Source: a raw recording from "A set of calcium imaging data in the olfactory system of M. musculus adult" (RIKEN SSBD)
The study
In vivo two-photon GCaMP imaging of sensory neurons, their axon terminals in olfactory bulb glomeruli, and mitral/tufted cells, comparing activity during nasal airflow and during odors at several dilutions.

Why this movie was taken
It is one trial of a valeraldehyde and benzaldehyde concentration series that includes blank trials. A living, tracheotomized mouse expresses GCaMP3 (brighter when calcium rises) in mitral/tufted cells; that the strip shows their dendrites in glomeruli is inferred. Odor and dilution (benzaldehyde 1:300) are read from the file label. Artificial sniffing, about one cycle per 0.6 s (inferred). Stimulus times are not recorded; odor onset near 55 s is inferred from other sampled trials of the series, offset unknown. Both panels show the same 437 x 24 µm strip, 0.66 µm per pixel. Top: fluorescence. Bottom: dF/F against the mean of 48-53 s (black no change, red +30%, yellow +80%, white +150% or more, blue -25%, cyan -50%), blurred, detector offset not subtracted. 207 frames, 0.106 s apart, each the mean of 3 scans, cover 48.0-69.9 s of 73 s. No motion or bleaching correction, so shifts or drift can mimic signal.

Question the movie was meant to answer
Does mitral/tufted cell calcium change during this trial, and if so where along the strip, when, in which direction, and with any relation to the sniff cycle?

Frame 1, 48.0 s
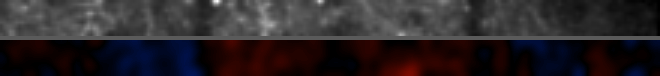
Mitral and tufted cells, the output neurons of the olfactory bulb, are at rest before the odor, with at most weak, uneven calcium differences along the strip. Each typically sends a primary dendrite into one glomerulus, where its tuft receives glutamate from sensory axons expressing a single odorant receptor type. Depolarization and spikes admit calcium, which GCaMP3 reports with a lag of a few tenths of a second; periglomerular and other inhibitory interneurons can push activity the other way. Because some sensory neurons also respond to airflow, artificial sniffing alone may pace these cells about every 0.6 s. The trial asks whether benzaldehyde at 1:300 adds to, suppresses or retimes that activity.

Here, mottled, fibrous neuropil is broken by two narrow dark gaps, probably the borders between glomeruli or groups of them. The stretch between the gaps is slightly above its own baseline mean, most clearly in one small spot, while part of the neighbouring neuropil is slightly below, and this change of sign falls near one gap. That would fit glomeruli at different sniff phases or levels of spontaneous activity, but noise or a small tissue shift could produce it too, and one frame cannot show a rhythm.

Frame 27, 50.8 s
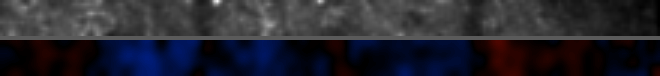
Mitral and tufted cell calcium rises and falls about every 0.6 s without building up, so these cells are already paced at the artificial sniff rate before odor. Between the two dark gaps, the patch around the bright fibrous streak peaks at 48.6, 49.3, 49.8 and 50.4 s, at up to +10% on average and about +20% at its strongest spot, and falls below baseline in between. The neuropil nearer the second gap follows almost in step. Beyond the second gap, smaller peaks come near 49.0, 49.6, 50.2 and 50.8 s, nearly in antiphase, so territories prefer different sniff phases.

The territory just across the first gap adds a larger burst at 48.7 s, about +17% overall and +25% along a straight process, in time with one of these peaks. The outermost neuropil rises once, to about +11%, at 49.9 s.

In anesthetized mice, sensory terminals lock to the sniff, and so do mitral and tufted cells without odor (PMC7378796), so airflow-driven glutamate release is the probable pacemaker. Dendrites sharing a glomerulus receive that input together and are electrically coupled, which would make a whole patch move as one. The fibres stay in place, and opposite phases argue against a uniform focus shift. Later odor effects must exceed or retime this rhythm.

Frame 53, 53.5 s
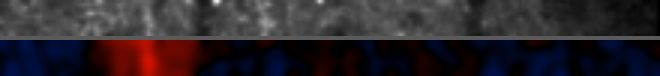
Mitral/tufted dendrites in one territory, beside the first dark gap, fire a synchronized calcium burst twice more before the expected odor onset. Their calcium is about 10% low at 51.4 s, reaches about +15% by 51.7 s, is back at baseline by 52.0 s, then reaches about +16% at 53.5 s, with +23% along one straight process that brightens in place. Both rises fill the same patch and stop sharply at the gap, which supports it as a glomerular border and argues against tissue shift.

Smaller peaks at 52.4 and 52.9 s fill the time between, so this territory follows the 0.6 s sniff rhythm at very uneven strength, and its bursts, three and five cycles apart counting the one at 48.7 s, are large versions of a regular event. Bursting external tufted cells, coupled through shared glutamate and gap junctions, could amplify the airflow input on some sniffs and not others. Because the baseline includes two of these bursts, mild negative values here need not mean inhibition.

Between the gaps, the two larger patches keep their own rhythm of about 5%. One small spot between them stays raised from 52.1 to 53.0 s while the neuropil around it dips, probably a single dendrite or cell acting apart from its neighbours.

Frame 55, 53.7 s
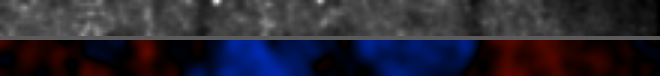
The burst beside the first gap ends just as calcium falls across the gap, so neighbouring glomeruli are active out of step before the odor. By 53.6 s the bursting tuft has weakened, and by 53.7 s only a trace remains along its straight process. Over the same 0.2 s, two patches between the gaps drop from near baseline to about 7-10% below it, deepest at about -15% around the fibrous streak, and neuropil beyond the second gap rises by about 6%.

The two falling patches are each about 75-80 µm wide, a typical size for a mouse glomerulus, and a strip near baseline separates them. The stretch between the gaps, treated earlier as one territory, therefore probably holds at least two glomeruli.

The fall is the trough of the 0.6 s rhythm these patches have followed since 48 s, and the rise beyond the second gap is that territory's usual opposite phase. Loss of airflow-driven excitation late in a sniff, with periglomerular inhibition, would lower their calcium this way. Opposite changes across the gaps argue against a uniform focus shift.

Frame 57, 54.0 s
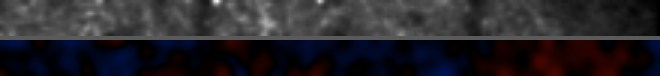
Mitral/tufted calcium between the two gaps recovers from its dip, so the drop was a brief trough and not lasting suppression. Both patches are still low at 53.8 s, by when the dip also reaches faintly into the strip separating them. By 54.0 s the patch beside the first gap is back at or slightly above baseline, with its fibrous streak brightening in place, while the patch nearer the second gap stays slightly low. This unequal recovery weakly favours two glomeruli.

Renewed airflow-driven glutamate release or waning periglomerular inhibition could readmit calcium this quickly, since GCaMP3 rises faster than it decays. A dip of about 0.3 s would fit within one sniff, but a reversible focus shift from a pulse or breath is also possible.

Across the first gap, the burst's last trace is gone by 53.8 s and calcium settles slightly below its mean. Beyond the second gap, calcium stays modestly raised throughout, so territories remain out of step before the expected odor.

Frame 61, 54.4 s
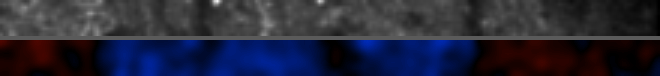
Mitral/tufted calcium falls together in three neighbouring territories, so the patch that burst alone at 53.5 s now moves in step with the two between the gaps. At 54.1 s calcium peaks weakly, by about 3-4%, in the streak and burst patches. It is near baseline by 54.2 s, then drops through 54.3 s to roughly 10% below the mean at 54.4 s. Neuropil on both outer sides is slightly raised, and the narrow strip between the two inner patches is again spared, as at 53.7 s, which strengthens the case for two glomeruli.

This trough follows the last by about 0.6 s, and the two inner patches have repeated such a cycle about ten times since 48 s. Airflow-paced excitation with a lull or periglomerular inhibition between inhalations is therefore the likely cause, although no sniff trace confirms it. Sharp territorial edges and fixed fibres argue against sideways motion, and the opposite phase beyond the second gap argues against a uniform focus shift. The fall precedes the inferred odor onset, so it is probably not odor-evoked suppression.

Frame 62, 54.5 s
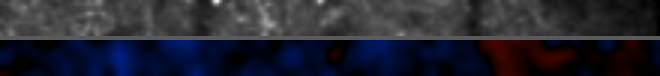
Mitral/tufted calcium begins to recover in all three territories that fell together, so this second trough, like the first, is brief. Recovery is uneven. Between the gaps, the streak patch goes from about 10% below its mean to about 3% below in 0.1 s, the patch nearer the second gap recovers to about -4%, and the burst patch stays lowest at about -6%. The streak patch also led the recovery at 54.0 s, which weakly supports separate glomeruli with their own timing.

The return falls where the 0.6 s rhythm predicts the next rise, so renewed airflow-driven glutamate release, with fading periglomerular inhibition, is the likeliest cause; one frame step is close to the noise.

The outer neuropil beyond the burst patch moves the other way, from slightly raised to slightly low, while neuropil past the second gap stays raised near its border. Such opposite changes argue against uniform brightening and fit different sniff phases. No territory shows an odor-like rise yet.

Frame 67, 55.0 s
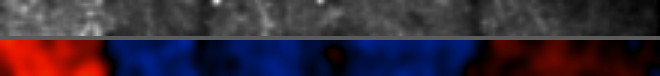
Mitral and tufted dendrites in the outermost territory, beyond the burst patch, switch on abruptly, probably the first response to benzaldehyde. Their calcium stays at or slightly below baseline through 54.9 s, then reaches about +25% by 55.0 s, up to +35% in places, across about 70 µm, larger than any earlier swing. Fine processes brighten in place and the rise stops sharply at the burst patch, revealing a glomerular border without a dark gap. Odor inhaled in one sniff could make converging sensory axons release glutamate almost together. One frame cannot show whether this outlasts a spontaneous burst.

The three inner territories show no such rise. The streak patch peaks weakly at 54.6-54.7 s, then all three fall by 54.9 s to about 8-9% low at 55.0 s. This third trough comes about 0.6 s after the last, on the sniff-rate rhythm, while neuropil past the second gap again rises in opposition. Because the fall begins before the outer response and on schedule, lateral inhibition from that response is unlikely to have started it.

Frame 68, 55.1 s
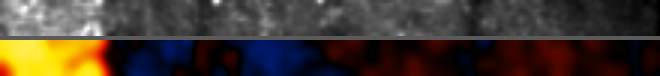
Mitral/tufted dendrites in the outermost territory keep gaining calcium, roughly tripling their rise from about +25% to nearly +80% in 0.1 s. This is more than four times any pre-odor swing here, which strengthens the case for a benzaldehyde response, although duration is still untested. The whole 70 µm territory climbs together, its processes brightening in place up to the same sharp border with the burst patch. Shared glutamate from converging sensory axons, probably amplified by external tufted cells and dendritic coupling, would recruit the tuft this way. GCaMP3's lag means the firing probably began before the visible rise.

The neighbours show no matching suppression. The burst patch loses part of its trough, and the patch nearer the second gap goes from below baseline to slightly above, so any lateral inhibition is not yet evident. The streak patch stays mildly low, so its earlier lead in recovery is not a fixed order. Neuropil past the second gap remains modestly raised.

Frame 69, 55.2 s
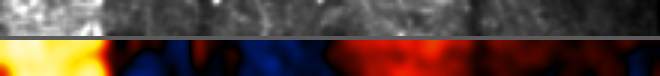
Mitral/tufted dendrites in a second territory, the patch nearer the second gap, now join in, probably responding to the same benzaldehyde inhalation 0.1-0.2 s after the outermost one. Their calcium jumps from slightly above baseline to about +20% in one frame, up to +40% in places, across roughly 90 µm, with fibres brightening in place. The rise stops at the streak patch and at the second gap, which strongly supports two glomeruli between the gaps. In other work, glomeruli recruited by one odor differ in latency within a sniff, often because of receptor affinity; a weaker-driven receptor type could explain this delay. The jump barely exceeds the pre-odor bursts of its neighbour, although it is well above this patch's own earlier swings, so a spontaneous or airflow-driven burst remains possible until it persists or repeats.

The outermost tuft gains more slowly, to a little over +100%. The streak patch stays about 5% low, deepest around its fibres, and the burst patch is mixed. Inhibition from active neighbours could hold the streak patch down, but it was low beforehand, so this could equally be its ordinary trough.

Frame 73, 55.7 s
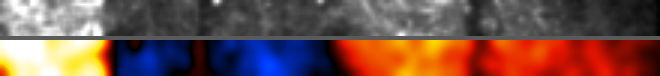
Mitral/tufted dendrites near the second gap are driven a second time, and the territory beyond that gap now joins them, as a second odor-laden inhalation would produce. The first response near the gap sags from about +23% to +16% by 55.4 s, then climbs to about +50% by 55.7 s. The two steep rises lie about 0.5 s apart, close to one sniff. Repetition makes a lone spontaneous burst less likely. Beyond the gap, calcium first falls to baseline, then reaches about +30% in 0.2 s, perhaps because this weaker-driven input needs more odor to accumulate. These two territories moved in opposition before the odor and now rise together.

The outermost tuft instead climbs smoothly to a plateau near +125%, above +145% in places; strong drive and GCaMP3's slow decay could blur individual sniffs.

The streak patch deepens to about -13%, and to -20% around its fibres, with the burst patch milder. Both are now low for longer than their earlier 0.3 s troughs and miss the expected rebound, which favours odor-evoked suppression, probably through periglomerular or other lateral inhibition, although reduced airflow drive remains possible.

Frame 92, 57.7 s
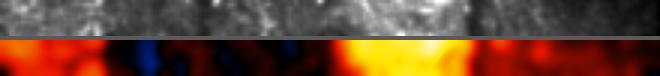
Mitral/tufted dendrites near the second gap now fire with every sniff and grow stronger, while the outermost tuft adapts, probably under continuing benzaldehyde. Near the gap, calcium peaks at 55.8, 56.4, 57.0 and 57.6 s, at about +63, +80, +87 and +87%, and falls by 25-35% between peaks. The 0.6 s spacing matches the artificial sniff. The territory beyond the gap pulses at the same rate about 0.1 s earlier, and its peaks weaken from +43% at 56.3 s to +27% at 57.5 s.

The outermost tuft falls from about +125% to +33%, with sniff-sized shoulders late in the decline. Because neighbours still respond, odor removal alone poorly explains this. Sensory adaptation or GABAergic presynaptic inhibition of the strongly driven axon terminals is plausible.

The streak patch stays about 10-15% low until 57.0 s, suppressed over several sniffs, and its own pulses are smaller and sit on that depression. At 57.1 and 57.7 s they reach -6 and then +2%, as the outermost tuft weakens, which would fit release of inhibition. The burst patch averages only a few percent low, most clearly along its straight process, so suppression there is weak.

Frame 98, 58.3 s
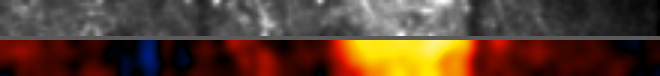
Mitral/tufted dendrites near the second gap complete another sniff-locked cycle of odor-driven activity, while the outermost tuft loses most of its remaining response. Near the gap, calcium dips from its peak to about +50% at 57.9 s and returns to +86% by 58.2 s, 0.6 s after the last peak. The territory beyond the gap peaks at 58.1 s at about +20%. Compared with the pre-odor rhythm, the tuft near the gap now peaks almost 0.1 s earlier in the cycle and the territory beyond it about 0.1 s later, so two neighbours that alternated under airflow alone are nearly aligned. Odor-driven receptor input arriving at its own time after inhalation, replacing the airflow input, could retime them this way.

The outermost tuft makes a last small peak of about +32% at 58.0 s, then drops to about +9% by 58.3 s. Its peaks have shrunk with each sniff, which favours adaptation or growing feedback inhibition.

The streak patch dips to -6% at 58.0 s but reaches about +9%, and +15% around its fibres, by 58.3 s, so its sustained suppression has lifted, probably through disinhibition or renewed sniff-paced drive. A narrow process in the burst patch stays about 10% low throughout, perhaps locally inhibited or measured against a baseline containing its burst.

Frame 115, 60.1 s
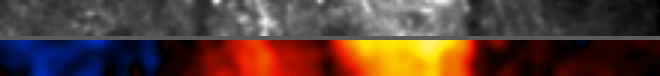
Mitral/tufted activity shifts between territories: the outermost tuft goes from excited to below its resting mean, while the streak patch turns from suppressed to excited. The outermost tuft's sniff-rate peaks shrink from about +17% at 58.5 s to +5% at 59.3 s and below zero at 59.8 s, and it ends about 9% low. The streak patch gains with almost every sniff, peaking at +14% at 58.9 s, +21% at 59.6 s and +25% at 60.1 s, about 40% around its fibres, well above its pre-odor peaks and confined to the stretch between the first gap and the still-active tuft.

These two territories alternate, one peaking as the other dips, at opposite sniff phases. Lateral inhibition could link them, but different input timing would look the same. The streak patch's rise may be disinhibition or delayed odor excitation.

Dendrites near the second gap keep cycling between about +47 and +81% every 0.6 s, so drive continues and odor removal alone explains the outermost undershoot poorly; adaptation or inhibition is likelier. Beyond that gap, peaks still occur each sniff but fade from about +17% at 59.3 s to +10% at 59.9 s.

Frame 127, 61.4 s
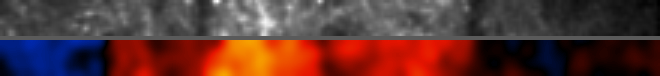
Mitral/tufted activity shifts from the patch nearest the second gap to the streak and burst patches, probably because benzaldehyde is leaving the inhaled air. The formerly dominant patch peaks at about +78% at 60.5 s, makes one weaker peak of +56% at 61.1 s, then falls to about +25% at 61.4 s. In sibling trials with benzaldehyde at 1:2700 and with valeraldehyde, the same patch also loses its odor response near 61 s, which points to the end of the stimulus more than to adaptation, although no stimulus trace confirms it.

The streak patch stays near +25-30% until 61.1 s, then steps up to about +46% at 61.4 s. The burst patch joins it at 61.3 s, rising from about baseline to +15% along fixed processes and up to its sharp border with the outermost tuft. Both therefore change at the presumed odor offset. Release from inhibition as their neighbour quiets would fit, as would renewed airflow drive or an off response; the streak patch's earlier climb began during the odor and needs a separate or longer-lasting cause.

The outermost tuft stays about 10-15% low throughout with its sniff rhythm almost absent, so a sniff-phase trough does not explain it. Lasting inhibition or reduced sensory drive is likelier.

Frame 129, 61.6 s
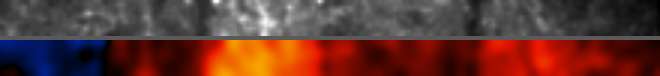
Mitral/tufted dendrites beyond the second gap switch on while the formerly dominant tuft just across that gap keeps quieting, so these two neighbours no longer share a drive. Beyond the gap, calcium goes from about baseline to +19% in one frame, then to +24%, and about +30% along a thin oblique process that brightens in place. This rise comes 0.5 s after the territory's last weak peak at 61.1 s, on the sniff rhythm. Near the gap, calcium falls from about +25% to +12%, still declining since its weakened peak at 61.1 s.

During the odor these territories peaked together within 0.1 s, whereas before it they alternated. Their opposition now probably reflects fading benzaldehyde drive to one glomerulus and renewed sniff-paced firing in the other, through disinhibition, an off response or a return of airflow-driven input.

The streak patch edges up from about +46 to +49%, so it is not simply following its weakening neighbour. The burst patch slips to about +9%, and the outermost tuft is still about 6-8% low.

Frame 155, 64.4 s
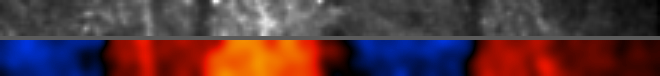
Mitral/tufted dendrites near the second gap go from excitation into undershoot, following the course the outermost tuft took earlier. Their calcium reaches baseline by 61.9 s and ends about 11% low, and its 0.6 s rhythm almost vanishes. The outermost tuft is also low and nearly without rhythm. Loss of the rhythm as well as the mean argues for real silencing of both strongly excited territories, by lasting inhibition, sensory adaptation or afterhyperpolarization, more than for bleaching or focus drift.

Their neighbours fire on every sniff instead. The streak patch peaks at about +60% at 61.8-61.9 s, 75% at its strongest, then swings between about +35-40 and +55% every 0.6 s. The burst patch pulses with it, reaching +21 to +29% on its larger peaks. Such a plateau requires continued firing, probably through disinhibition or an off response.

Dendrites beyond the second gap pulse too, largely in opposition to the streak patch as before the odor, with peaks of about +44% at 62.1 s, +53% at 62.7 s, +38% at 63.3 s, +26% at 63.8 s and +23% at 64.5 s, strongest along the oblique process. The first two exceed or match their odor-period maximum. Each sniff thus recruits these cells less, as a transient after-effect of the odor wears off.

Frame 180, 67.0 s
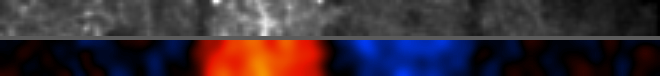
Mitral/tufted territories return unevenly toward their sniff-paced state, probably as benzaldehyde's after-effects wear off. The outermost tuft, low since about 60 s, recovers in sniff-sized steps: its peaks rise from about -8% at 65.2 s to -6% at 65.8 s, -3% at 66.4 s and 0 at 67.0 s, with troughs near -12% between the early ones. These peaks fall between those of the streak patch. Returning rhythm together with a rising mean suggests that inhibition, adaptation or afterhyperpolarization is fading, and argues against bleaching.

The burst patch keeps pulsing about every 0.6 s, but its peaks shrink from +26% at 64.9 s to about +12% at 66.2 and 66.7 s, and at 67.0 s it is in a trough at baseline, so that low value is one phase of a cycle. Dendrites beyond the second gap, including the oblique process, give two last small peaks near +8% by 65.7 s and then settle at baseline.

Two territories stay displaced. The streak patch cycles between about +30-40 and +45-50%; the tuft near the second gap stays about 12% low and almost without rhythm. Disinhibition by this quiet neighbour could sustain the streak patch's firing, as could a slow off response.

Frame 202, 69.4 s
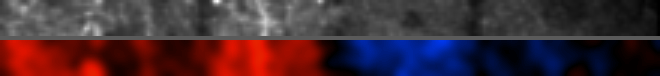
Mitral/tufted cells in the outermost tuft regain excitability, rising above rest on each sniff for the first time since their long undershoot. Their peaks grow from about +10% at 67.6 s to +13% at 68.2 s, +18% at 68.7 s and +20% at 69.4 s, with returns to baseline or slightly below between them. The 0.6 s spacing shows that sniff-paced input again drives them, and more strongly than before the odor, when this tuft barely followed the rhythm. Inhibition, adaptation or afterhyperpolarization has probably worn off, perhaps with some residual benzaldehyde or raised excitability adding to the airflow input.

The burst patch also strengthens, to about +20% at 67.3 s and +34% at 68.0 s, nearly 50% along its straight process, then about +21% at 68.5 and 69.1 s. It falls as the outermost tuft rises on each sniff, consistent with separate glomeruli at different phases.

The streak patch pulses near the burst patch's phase, its peaks easing from about +47 to +36%, and is in a trough at +22% at 69.4 s. The tuft near the second gap stays about 12% low throughout with no clear rhythm. Beyond the gap, calcium is a few percent low.

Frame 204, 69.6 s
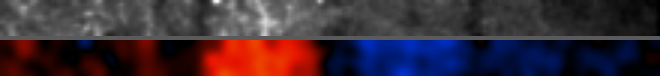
Mitral/tufted dendrites in the outermost tuft end their burst as those in the streak patch gain calcium, one more turn of the sniff-rate alternation these two territories have followed for several cycles. The outermost tuft falls from about +20% through +15% at 69.5 s to about +5%, with only patchy activity left. Over the same 0.2 s, the streak patch climbs from about +22 to +31% right up to the first gap, its fibres brightening in place. Its low value at 69.4 s was therefore a sniff trough, not the start of a final decline.

Opposite sniff phases, set by when airflow-driven input reaches each glomerulus, explain this exchange most simply. Lateral inhibition could sharpen it, but repeated alternation alone cannot separate the two.

The tuft near the second gap stays about 12% low, showing that its long undershoot has not recovered; beyond that gap, calcium remains mildly low.

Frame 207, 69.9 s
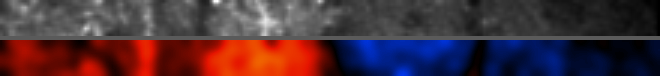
Mitral/tufted cells in the outermost tuft pass through a sniff trough and switch back on, about 0.5 s after their last peak at 69.4 s. Their calcium slips just below baseline at 69.7-69.8 s, then rises to about +14% across the territory at 69.9 s. The streak patch peaks during that trough, at about +42% and 50% around its fibres at 69.8 s, and eases as the outermost tuft returns. This continues their regular alternation and favours airflow-paced input at different sniff phases, although reciprocal inhibition could still contribute, and the final rise is a single frame.

The burst patch climbs with the streak patch, reaching about +19%, and +32% along its straight process, by 69.8 s, so these neighbours keep similar timing.

The tuft near the second gap ends about 13% low and without a clear rhythm, with milder lowering beyond it. The network has therefore regained sniff-paced activity but not its pre-odor balance: one formerly rhythmic glomerulus is quiet, while the outermost one follows the sniff more strongly than before the odor.

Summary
Mitral/tufted dendrites pool glutamate from sensory axons within glomeruli, while inhibitory interneurons probably couple neighbouring glomeruli; GCaMP3 reports the resulting calcium with a lag. The strip holds about five territories with sharp borders. Before odor (48-54.9 s), four of them rose and fell about every 0.6 s, by roughly 5%, with bursts to +17% in one; the territory beyond the second gap ran nearly opposite to the others. At 55.0 s, near the inferred odor onset, the outermost tuft switched on and reached about +125% by 55.5 s. The tuft near the second gap followed at 55.2 s and fired on every sniff, peaking near +80-87%, until a last weak peak at 61.1 s; the territory beyond that gap joined at 55.7 s. Meanwhile the streak patch fell to about -13%, turned positive from 58.3 s, stepped up at 61.2 s to about +60% and stayed raised. The outermost tuft was below rest from about 60 s and fired on each sniff again from 67.6 s. The tuft near the second gap fell below rest from 62.4 s, and stayed about 12% low and almost without rhythm.

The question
Yes, within the limits of one trial. Mitral/tufted calcium changes in both directions and by territory. A 0.6 s rhythm runs through the trial, matching the inferred sniff period, and explains over 70% of the pre-odor variance in three territories. During odor the tuft near the second gap pulses about four times more strongly and peaks almost 0.1 s earlier in the cycle, while the territory beyond it peaks about 0.1 s later; both shifts recur, somewhat smaller, at 1:2700. No sniff trace proves the locking. Attribution to benzaldehyde is supported by the 1:2700 trial, which repeats the outermost and near-gap responses, the streak patch's suppression and its later excitation. In both valeraldehyde trials the outermost tuft is not excited. Changes near 61 s across trials suggest odor ends about then. The blank is not silent: its outermost tuft rises by up to 24% from 55.5 s, perhaps from residual odor, and the streak patch bursts once. Sideways motion is negligible, and lost rhythm makes the undershoots hard to explain by bleaching or drift, though small focus changes remain possible.

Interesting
1. The streak patch turns from suppressed to excited during the odor, then steps up near the presumed offset, and stays high. The step recurs at 1:2700 but not after valeraldehyde, where the patch only returns to baseline. This could be disinhibition or an odor-specific off response. I am confident of the reversal, not of its cause. Test: record the stimulus, vary its duration, and block GABA receptors locally.

2. The outermost tuft responds first and most strongly, yet decays while the tuft near the second gap keeps firing. It falls to half its peak by 57.4 s here and by 58.3 s at 1:2700, as expected if stronger receptor drive brings faster adaptation or presynaptic inhibition. Confidence is moderate, with one trial each. Test: image sensory terminals and mitral/tufted dendrites together across dilutions.

3. Odor brings the two territories flanking the second gap, which alternate under airflow alone, almost into phase. Odor-driven input may replace airflow timing with its own latency. Confidence is moderate. Test: record airflow, change the sniff rate, stop airflow, and compare phases across many odors and dilutions.

